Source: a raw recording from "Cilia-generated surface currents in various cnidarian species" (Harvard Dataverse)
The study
The authors filmed live cnidarians of many groups (corals, anemones, corallimorpharians, zoanthids, octocorals, hydrozoans, scyphozoans, cubozoans and a staurozoan) after applying a concentrated suspension of fluorescent beads to trace any water movement along the body surface. There are usually three specimens or colonies per species, with no recorded treatments or controls.

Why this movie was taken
It is one recording of the species survey, not chosen for what it shows. The animal is a scyphozoan, probably the small polyp stage (inferred). Beads of 63-75 µm were applied at an unrecorded time; they are bright dots, clumps or, out of focus, discs, and glow enlarges them. Cilia and tissue are not labelled; tints come from the red fluorescence lighting. Colour-camera video through a magnifying optic, whose edge is the round black border. 300 frames, 0.0667 s apart, from 7.0 to 27.0 s of a 28 s video (29.97 frames/s taken as real time); one frame in two kept, shrunk 2.25x, dark margins cropped. Scale and orientation are unknown. Beads can also move by sinking, leftover flow or the animal's movements, or stick in mucus; whole-view shifts and focus or brightness changes can come from camera or operator.

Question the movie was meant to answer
Do beads near the animal's surface move, and if so where, in what direction and how fast?

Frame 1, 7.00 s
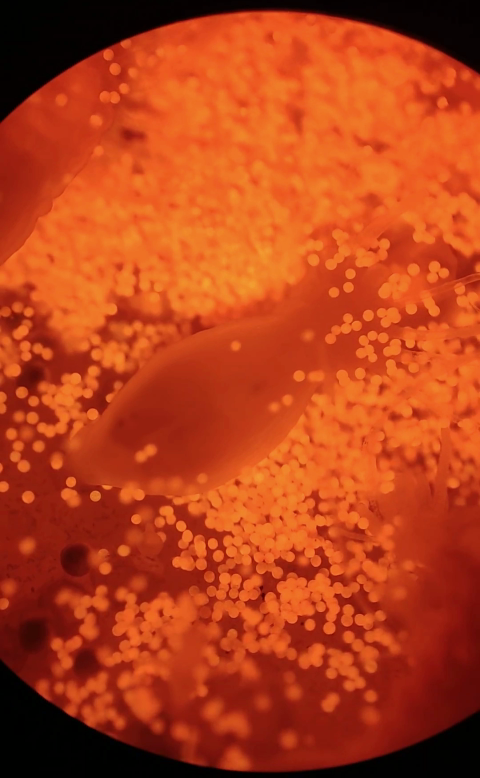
The animal is probably a scyphistoma, the polyp stage of this jellyfish, lying among settled beads. Its smooth, swollen body tapers to a blunt end, probably the foot, and at the other end narrows before a region with fine strands, which I read as the oral end with its tentacles. Against the beads, the body is roughly 2 mm long from foot to narrowing and about 2.5 mm with the oral end; if glow enlarges the beads, the true length is a little greater. That is somewhat larger than the 1.5 mm polyps of a related rhizostome, which carry 16 tentacles around the mouth disc (PMC8445090). Blurred tissue at two edges of the view may be neighbouring polyps.

In scyphozoan polyps generally, an outer epidermis and an inner gastrodermis sandwich a thin mesoglea. Both layers can carry cilia, while muscle and a nerve net move the tentacles and body, and stinging cells and mucus catch prey. Epidermal cilia beating in coordination could drive water along the surface, carrying food or clearing debris; the beads test whether they do so here.

The polyp looks extended, neither balled up nor sharply bent. Beads are heaped densely along both flanks, yet only a few lie over the body wall, with more around the presumed oral end. Sparse cover could reflect ciliary clearing, but beads rolling off a rounded body or uneven application would look the same. A single frame shows no flow, so ciliary transport remains untested.

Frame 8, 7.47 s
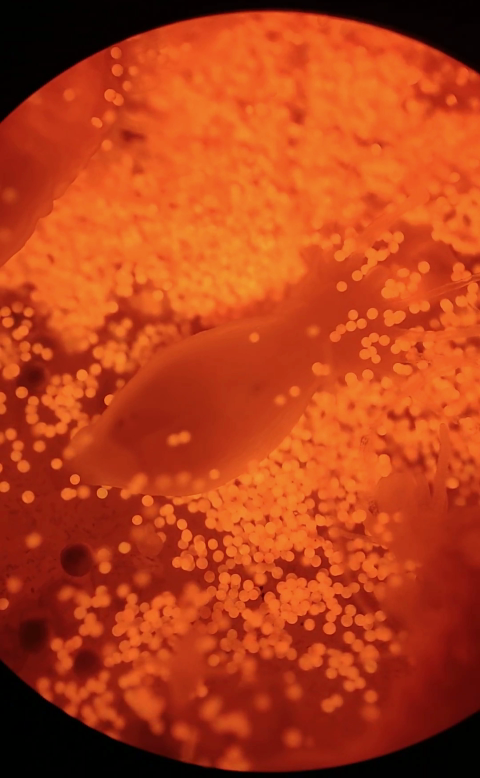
Water close to the polyp's body wall is carrying beads from the presumed foot toward the presumed oral end. A pair near the foot half advances about three and a half bead widths in 0.47 s, roughly 0.5 mm/s, or slightly more if glow enlarges the beads. It moves without jerks, turning slightly as it goes. Other beads over the body and around the oral end shift the same way, many by only about a bead width or less, while settled beads beside the polyp stay put. The body outline also holds still, so neither muscular contraction nor a camera shift explains the transport.

Epidermal cilia beating toward the mouth would produce such steady movement and could deliver particles to the tentacles. However, beads over the presumed neighbouring polyp and a blurred bead off the body drift in a similar direction, so leftover flow could contribute. The faster pair may sit higher in that flow, or nearer strong ciliary beating; these frames cannot separate the two.

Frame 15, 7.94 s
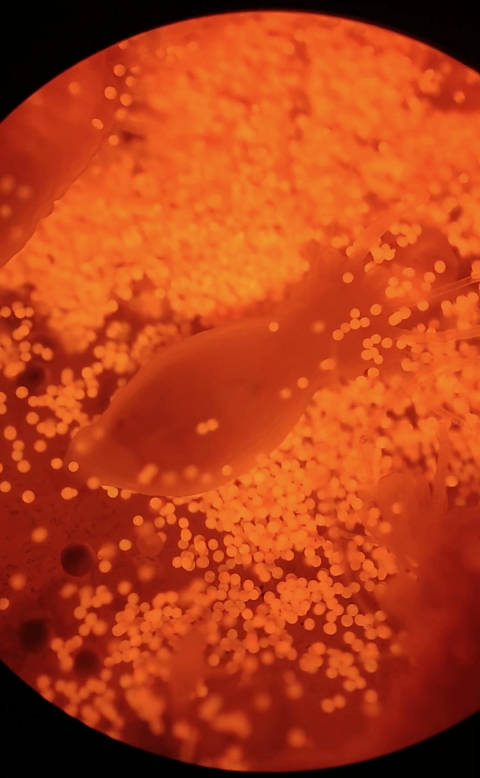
Transport over the polyp continues, a little slower for the leading beads. The paired beads advance almost another three bead widths, easing from roughly seven to six widths per second, still heading toward the presumed oral end while the body wall neither contracts nor shifts. A single bead nearer the opposite flank covers about two widths, as before. Beads by the narrowing before the oral end, and several along the near flank, move only about one or less.

At the foot, one bead slides more than a width across the tip and another creeps forward along the body margin, next to settled beads that stay still. Movement so close to the body fits epidermal cilia beating toward the mouth. The pair's easing could mean a weaker drive farther along the body, a change of height, or leftover flow dying away; the steady pace of the opposite-flank bead argues against a general decay, but one second is too short to decide.

Blurred beads off the body still drift the same general way, mostly at a quarter of the pair's speed or less. The extra speed over the polyp could therefore be ciliary, but height above the surface remains an alternative.

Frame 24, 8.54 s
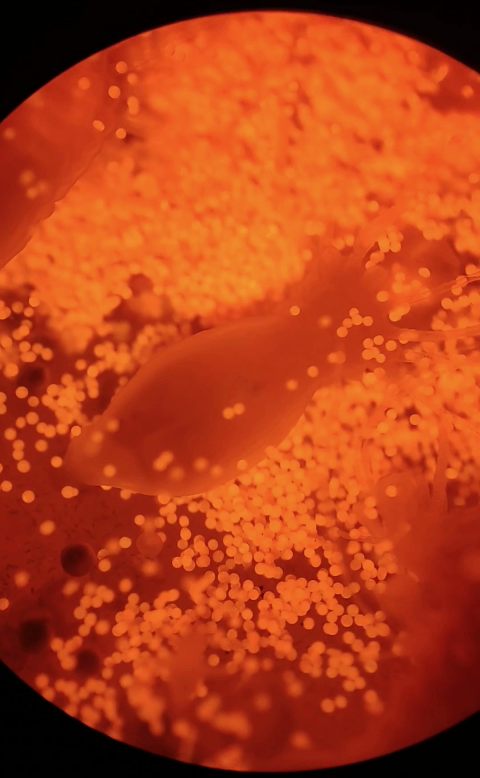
The polyp's surface is carrying beads around the foot itself. A sharply focused bead follows the curve of the tip for about three bead widths, then turns along the opposite flank. It speeds up on the way, from roughly four to almost seven widths per second, while settled beads within a few widths stay still. Another bead rises from the near margin onto the body wall, and two more on the foot advance over a width. A path that hugs the body this closely, speeding up without any contraction, fits epidermal cilia drawing water in at the foot and driving it toward the mouth. Ambient water bending around the polyp remains possible.

The paired beads advance about three more widths, but over 0.60 s, so they have slowed again, from roughly six to just under five widths per second. Because beads at the foot are speeding up meanwhile, this looks more like a change along the body, or in bead height, than a general loss of drive. Blurred beads off the body move about one width or less. Beads over the presumed neighbour advance about two, so that surface may also be ciliated, or it may share a wider flow.

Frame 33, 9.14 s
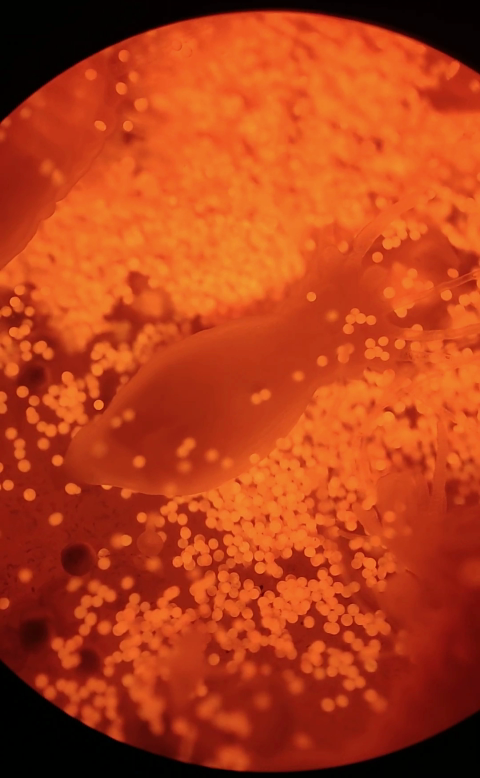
Epidermal transport continues along the polyp, and its speed now differs clearly from place to place. The bead that rounded the foot runs on beside the opposite flank for over three widths. It eases from roughly six and a half to four widths per second but stays within about a width of the margin. Beads on the foot half gain two to three widths, and the paired beads about three in 0.60 s, so their earlier slowing has not gone further.

At the narrowing the flow is weaker: a bead that had kept over four widths per second along the opposite flank drops toward two on arriving, most beads there gain one width or less, and the cluster at the oral end barely moves. Yet three beads along the outer rim of the oral region cover about two and a half widths, nearly as fast as the pair on the trunk. Flow toward the mouth is therefore uneven rather than simply fading. Weaker cilia, mucus or tentacles could hold back the slow beads; none of these is shown to act. No bead is seen entering a mouth, so feeding remains a guess.

The body wall neither contracts nor shifts. Off-body blurred beads move about a width or less, and those over the presumed neighbour one to two or slightly more, so a shared background current still cannot be excluded.

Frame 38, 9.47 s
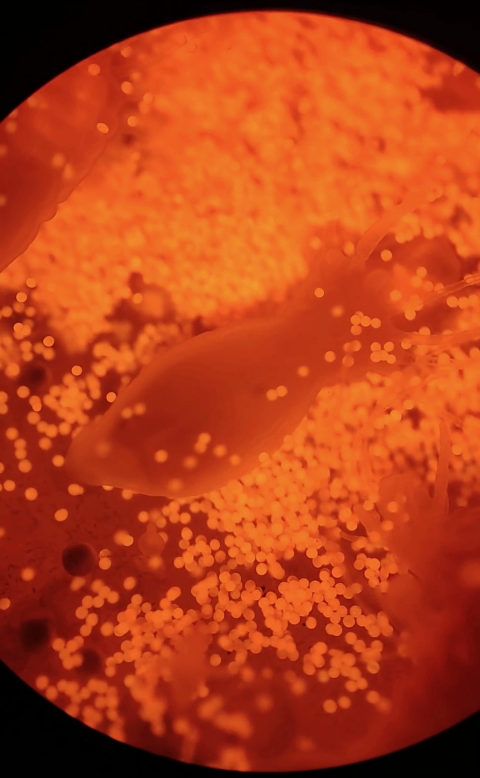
The polyp's epidermal surface still carries beads toward the presumed oral end, but beads lying close together on the foot half now travel at very different speeds. One fairly sharp bead gains about two widths in 0.33 s and a clumped pair just ahead about one and a half, while blurrier beads beside them gain only about half a width. One diffuse bead over the foot tip hardly moves. Steep shear close to a body wall, with beads at different heights, probably explains this better than patches of faster and slower cilia; either ciliary pumping or ambient flow would create such shear.

The bead beside the opposite flank eases further, to about four widths per second, still following the margin, and the mid-body pair also runs at about four. Around the presumed oral end, beads advance half to one width, and a group of four keeps its arrangement, perhaps held together by mucus. The body does not contract. Off-body and neighbour beads also drift, so the driver remains unsettled.

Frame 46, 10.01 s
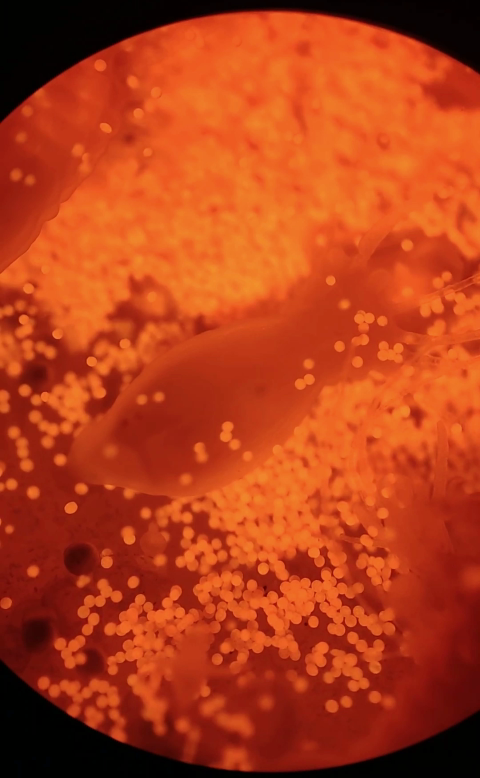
Water over the polyp still flows from the presumed foot toward the presumed oral end, in layers moving at different speeds. On the foot half, the fairly sharp bead gains about three and a half widths in 0.54 s, catches a blurrier bead that gains about one, and overlaps it without nudging it aside. That supports the earlier reading of beads at different heights in a sheared layer rather than patches of fast and slow cilia. The clumped pair just ahead advances one and a half to two widths while swinging round, as particles do in shear. The mid-body pair keeps to roughly four to five widths per second. The sharp bead's six or more widths per second nearly match what the pair reached over the same part of the foot half at the start, so three seconds in, the drive shows no clear decay there.

Near the oral end most beads gain only half to one and a half widths, a few on the rim over two, and the group of four stays together. No contraction is visible. Sustained pace suits epidermal cilia, but a bead outside the foot gains about a width, and beads on the presumed neighbour also drift; a wider current remains possible.

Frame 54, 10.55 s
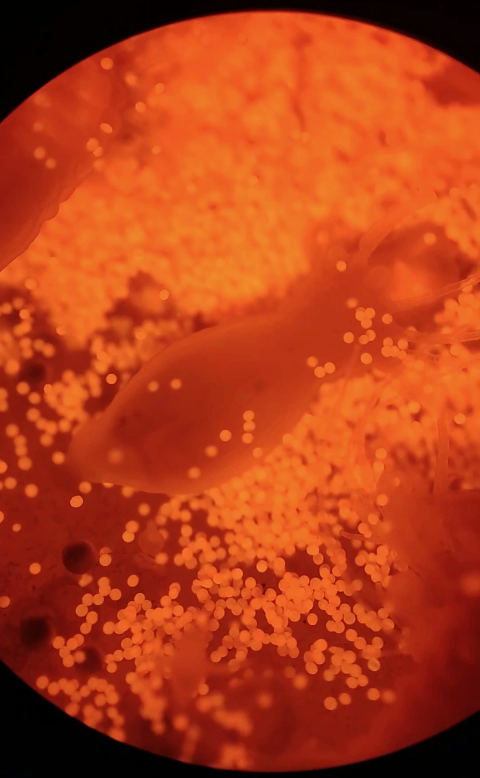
The polyp's surface flow continues as sliding layers, and the overlapping beads now confirm it. On the foot half, the sharper bead slides clear of the blurrier one, gaining nearly three widths in 0.54 s against about one. They neither stuck together nor deflected each other, so they probably lay at different heights. The clumped pair gains about two widths and the mid-body pair about two, at roughly four widths per second. The drive has held for over three seconds without contraction.

Water over the presumed neighbours also moves fast, each along its own body. Beside the first, one bead covers about two and a half widths at a steeper angle than the flow here. Beside the other, which carries tentacle-like strands, several beads gain over two widths in a direction some 70-80 degrees away from the flow on this polyp, heading for those strands. Three bodies each with flow along their own flank favour ciliated surfaces over one uniform current, though a current steered by the bodies could look similar. Beads off the body still advance up to about a width, so some ambient drift remains. At the oral end half the beads gain under a width, but five along the rim gain over two, so flow there is uneven rather than stalled.

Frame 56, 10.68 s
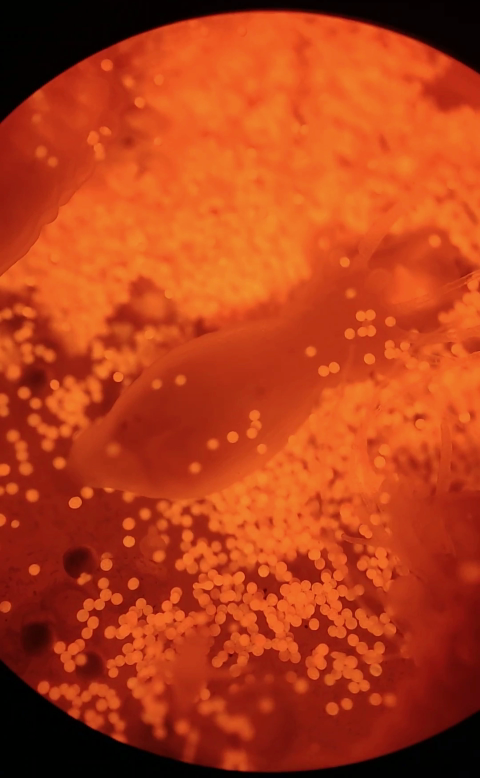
The polyp itself does nothing new here. It shifts by about half a bead width together with the settled beads and pits around it, keeping its shape, so this is the dish or camera being nudged rather than a muscular contraction. Beads over the body do not follow that shift. Relative to the body wall, most move half to one width in 0.13 s, partly across the long axis rather than only toward the presumed oral end. Even the diffuse bead over the foot, slow before, moves about a width.

That common sideways swing is probably water lagging behind a jolted dish, or parallax between beads at different heights, not a new direction of ciliary beating. Lagging water would mean these beads are free of the epidermis; parallax alone would show only that they lie at other heights than the body outline, which a bead stuck on top of a rounded body also would. The bead along the opposite flank still advances toward the presumed mouth, so axial transport probably continues, but speeds from this interval cannot be credited to cilia.

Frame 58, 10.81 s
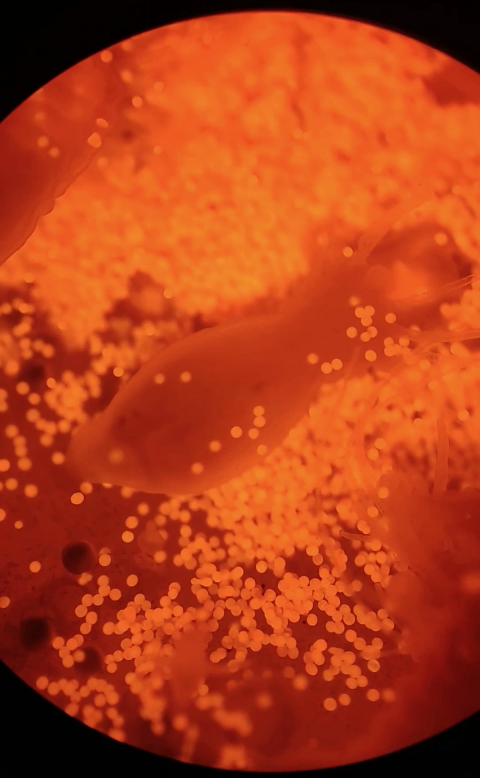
The polyp keeps its shape while water still passes along it toward the presumed oral end. The body, pits and settled beads again shift together by under half a bead width, so the nudge has not finished and no muscular contraction is visible.

Relative to the body wall, the sharper beads at mid-body gain roughly half a width or more in 0.13 s, mostly along the long axis. That is near their earlier four to five widths per second, so the underlying flow probably persists through the disturbance. Blurrier beads instead swing across the axis: the diffuse one over the foot moves about a width sideways. Because the swing depends on focus, and so probably on height, parallax or sheared, jolted water explains it better than cilia changing their beat.

Near the oral end, the group of four loses its neat arrangement as another bead closes on it. That weakens my suggestion that mucus bound them, though overlapping beads at different heights could also separate this way.

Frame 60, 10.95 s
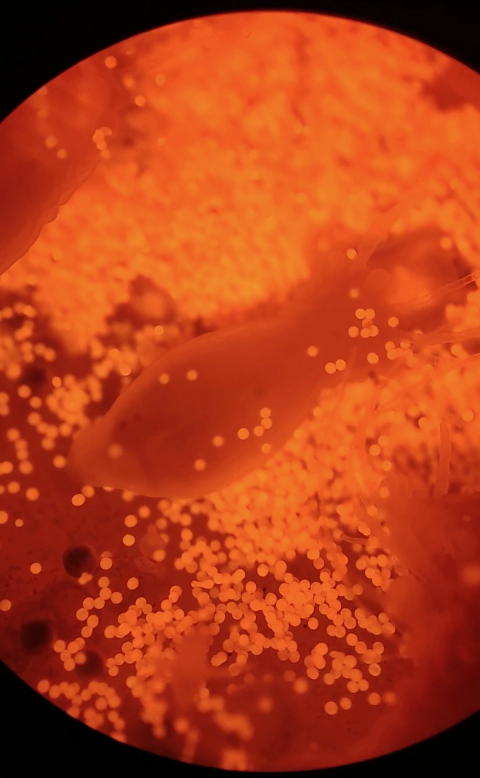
Water above the polyp keeps running toward the presumed oral end while the nudge plays out. The body, pits and settled beads again move together by about a third of a bead width, and the polyp keeps its shape, so muscle is still not involved. Relative to the body wall, the mid-body pair and the sharper beads by the far flank gain roughly half a bead width in 0.13 s. That is close to their pace before the jolt, so whatever drives the axial flow has survived it, as steadily beating epidermal cilia would, though a persistent current could too.

Blurrier beads still depart from this path. The diffuse bead over the foot, and two near the narrowing, slide across the axis by around two-thirds to one bead width. Their apparent sideways motion still fits parallax, or jolted water higher up, better than altered ciliary beating. Around the oral end, the sharper clustered beads barely advance, in keeping with the weaker flow seen there earlier.

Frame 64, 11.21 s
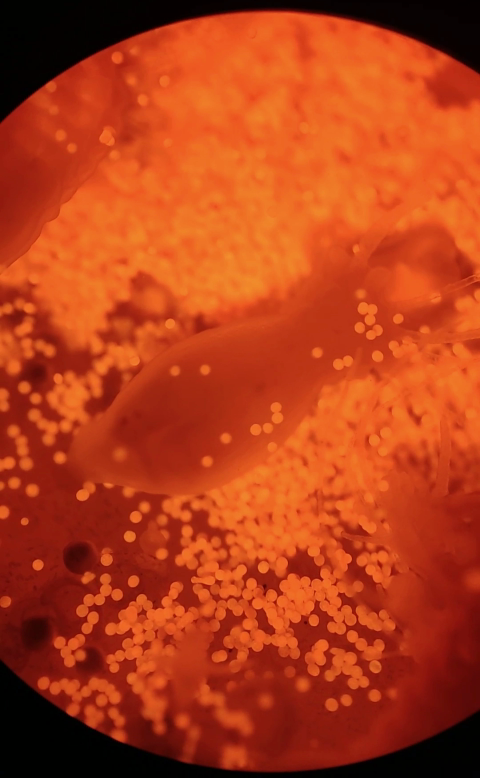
The polyp's surface flow runs on undisturbed toward the presumed oral end, and the wobble is now separable from it. The body rises by about a third of a bead width, drops back, and rises again without changing shape, so this is shaking of the dish or optics, not muscle. The diffuse bead over the foot swings the opposite way each time and comes almost back to its starting place when the body does. This reversal locked to the shaking points to parallax, making my earlier alternative of jolted water less likely.

Comparing moments when the body sits in the same place, the leading mid-body bead and those nearer the opposite flank gain about three-quarters to one width in 0.20 s, roughly four to five widths per second. Two lower on the foot half gain about half a width, and the oral cluster about a third. The pre-wobble pattern persists, as steadily beating epidermal cilia would produce, but cilia remain inferred and a maintained current is not excluded.

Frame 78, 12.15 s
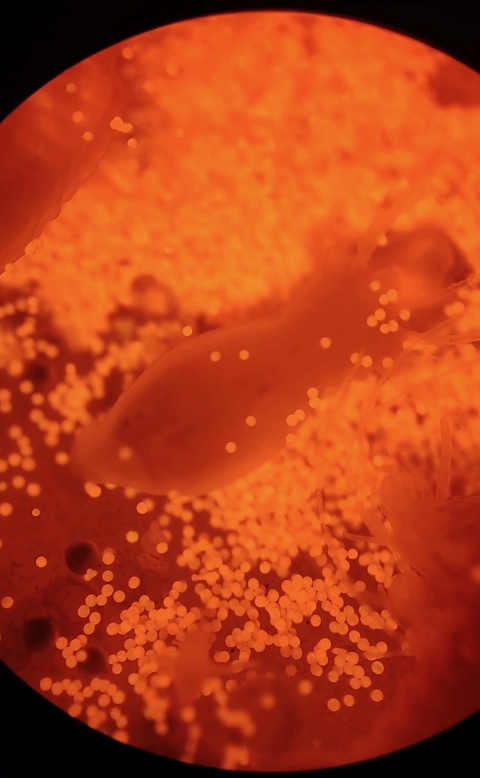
The polyp keeps its shape while its surface flow continues in a stable pattern: fastest along the opposite flank, slower on the near side, weakest from the narrowing onward. The body lies within about a quarter bead width of its starting place, so this interval gives cleaner speeds. A new bead follows the opposite margin for over five widths in 0.94 s, repeating the earlier bead's route. A newer pair on the mid-body gains nearly four, and two beads on the near side about two and a half. The bead left from the first fast pair has meanwhile reached the narrowing and slowed to under two widths per second, like most beads there. Two beads in succession hugging one flank fits steadily beating epidermal cilia, although ambient flow bending around the body could also repeat.

Beside the near margin, one bead moves about a width toward the polyp while its neighbour stays put, suggesting local inflow. A small bead beyond the foot also drifts about a width, so background flow remains. The diffuse foot bead barely advances; it may be held in mucus, or sit in slow water well above the surface.

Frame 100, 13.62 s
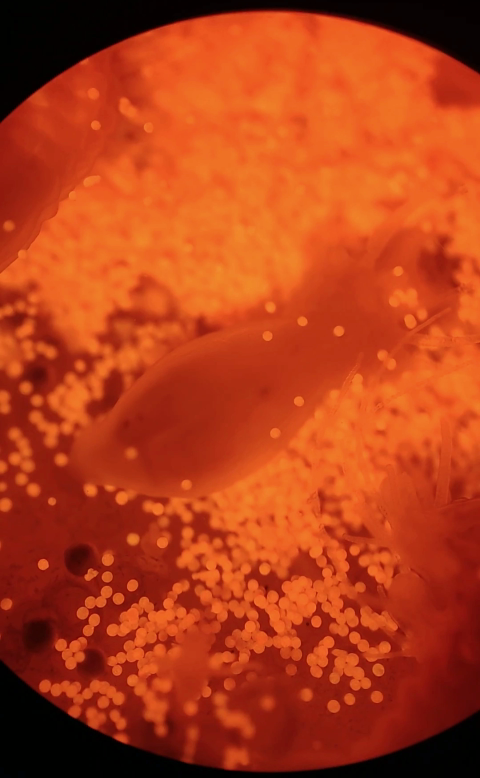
The polyp now moves its presumed oral end while surface flow along its unchanged trunk continues. The rounded tissue there changes shape and a thin, tentacle-like strand swings to a new angle. The trunk and settled beads stay put, so this is probably local muscle activity, although water pushing a slack tentacle is possible. Oral-end beads gain about two to three widths in 1.47 s; that movement may now contribute, so cilia cannot take all the credit.

Elsewhere the sheared pattern holds. The bead along the opposite flank covers about eight widths, the mid-body pair five to six while spreading apart, and two near-side beads four to five, yet one at the narrowing gains under two. Near the foot, a bead leaves its stationary neighbour and follows the margin for nearly three widths, speeding up, which fits local entrainment by epidermal cilia. The diffuse foot bead creeps about half a width, weakening my mucus suggestion. A small bead beyond the foot drifts two widths toward the polyp, so inflow or background current remains possible.

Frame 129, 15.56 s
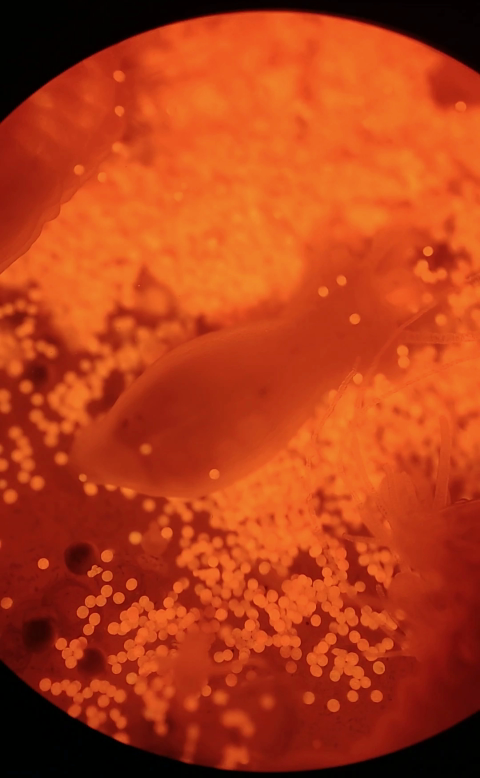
The polyp's surface flow slows where the body narrows before the presumed oral end, while the drive elsewhere holds. Along the opposite flank, a leading bead drops from roughly four to two widths per second on reaching the narrowing. Its follower closes from about four widths behind to two, then slows at the same place, from about four to two and a half. A near-side bead also brakes beside the tentacle-like strands. Yet the bead behind it speeds up to nearly four, and one along the presumed neighbour covers about eight widths, so this slowing is local rather than fading flow. Weaker cilia, water spreading around the tentacles, or beads rising into slower water could cause it.

A small particle beyond the foot speeds up and reaches the foot margin, supporting inflow there. The larger bead that had been sliding along the near foot margin stops at about 14.2 s, half tucked under the body edge, so not everything drawn in is carried on. The diffuse foot bead now gains over a width, so I drop the idea that mucus held it. Oral-end beads pass on three to four widths without visible capture. The free tip of the thin tentacle draws inward over the oral region by about a bead width, a slow bending that is probably muscular; the trunk does not contract.

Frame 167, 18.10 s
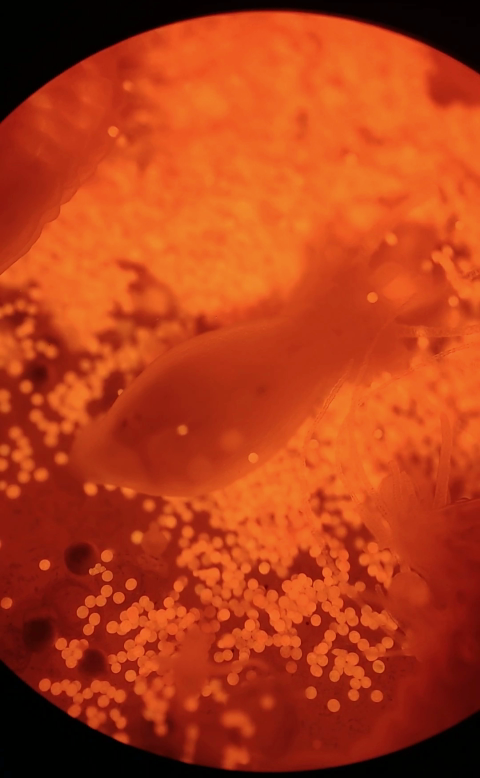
The polyp keeps carrying particles around its foot, and the small particle that had reached the foot margin now repeats the first bead's route. It rounds the tip and follows the opposite flank for about ten bead widths in 2.54 s, quickening from roughly three to five widths per second before easing to about three. This recurring acceleration around an unmoving trunk strengthens the case for ciliary entrainment, although ambient flow bending around the foot could also repeat.

One foot-half bead, almost still earlier, speeds up from about one to two widths per second as it comes into sharper focus, as it would on nearing a driven surface; the near-side bead holds about one and a half. At the narrowing, the pair continues at about two and a half, but a bead beside it makes only about one, so flow there is uneven rather than uniformly slowed.

A thin tentacle sweeps its free tip steadily inward across the oral region, by about two bead widths, and the oral tissue changes outline modestly, probably through local muscle activity. Such bending could bring a tentacle toward the mouth, but it carries no visible bead. A nearby bead pair swings round and advances about two widths; no capture is visible.

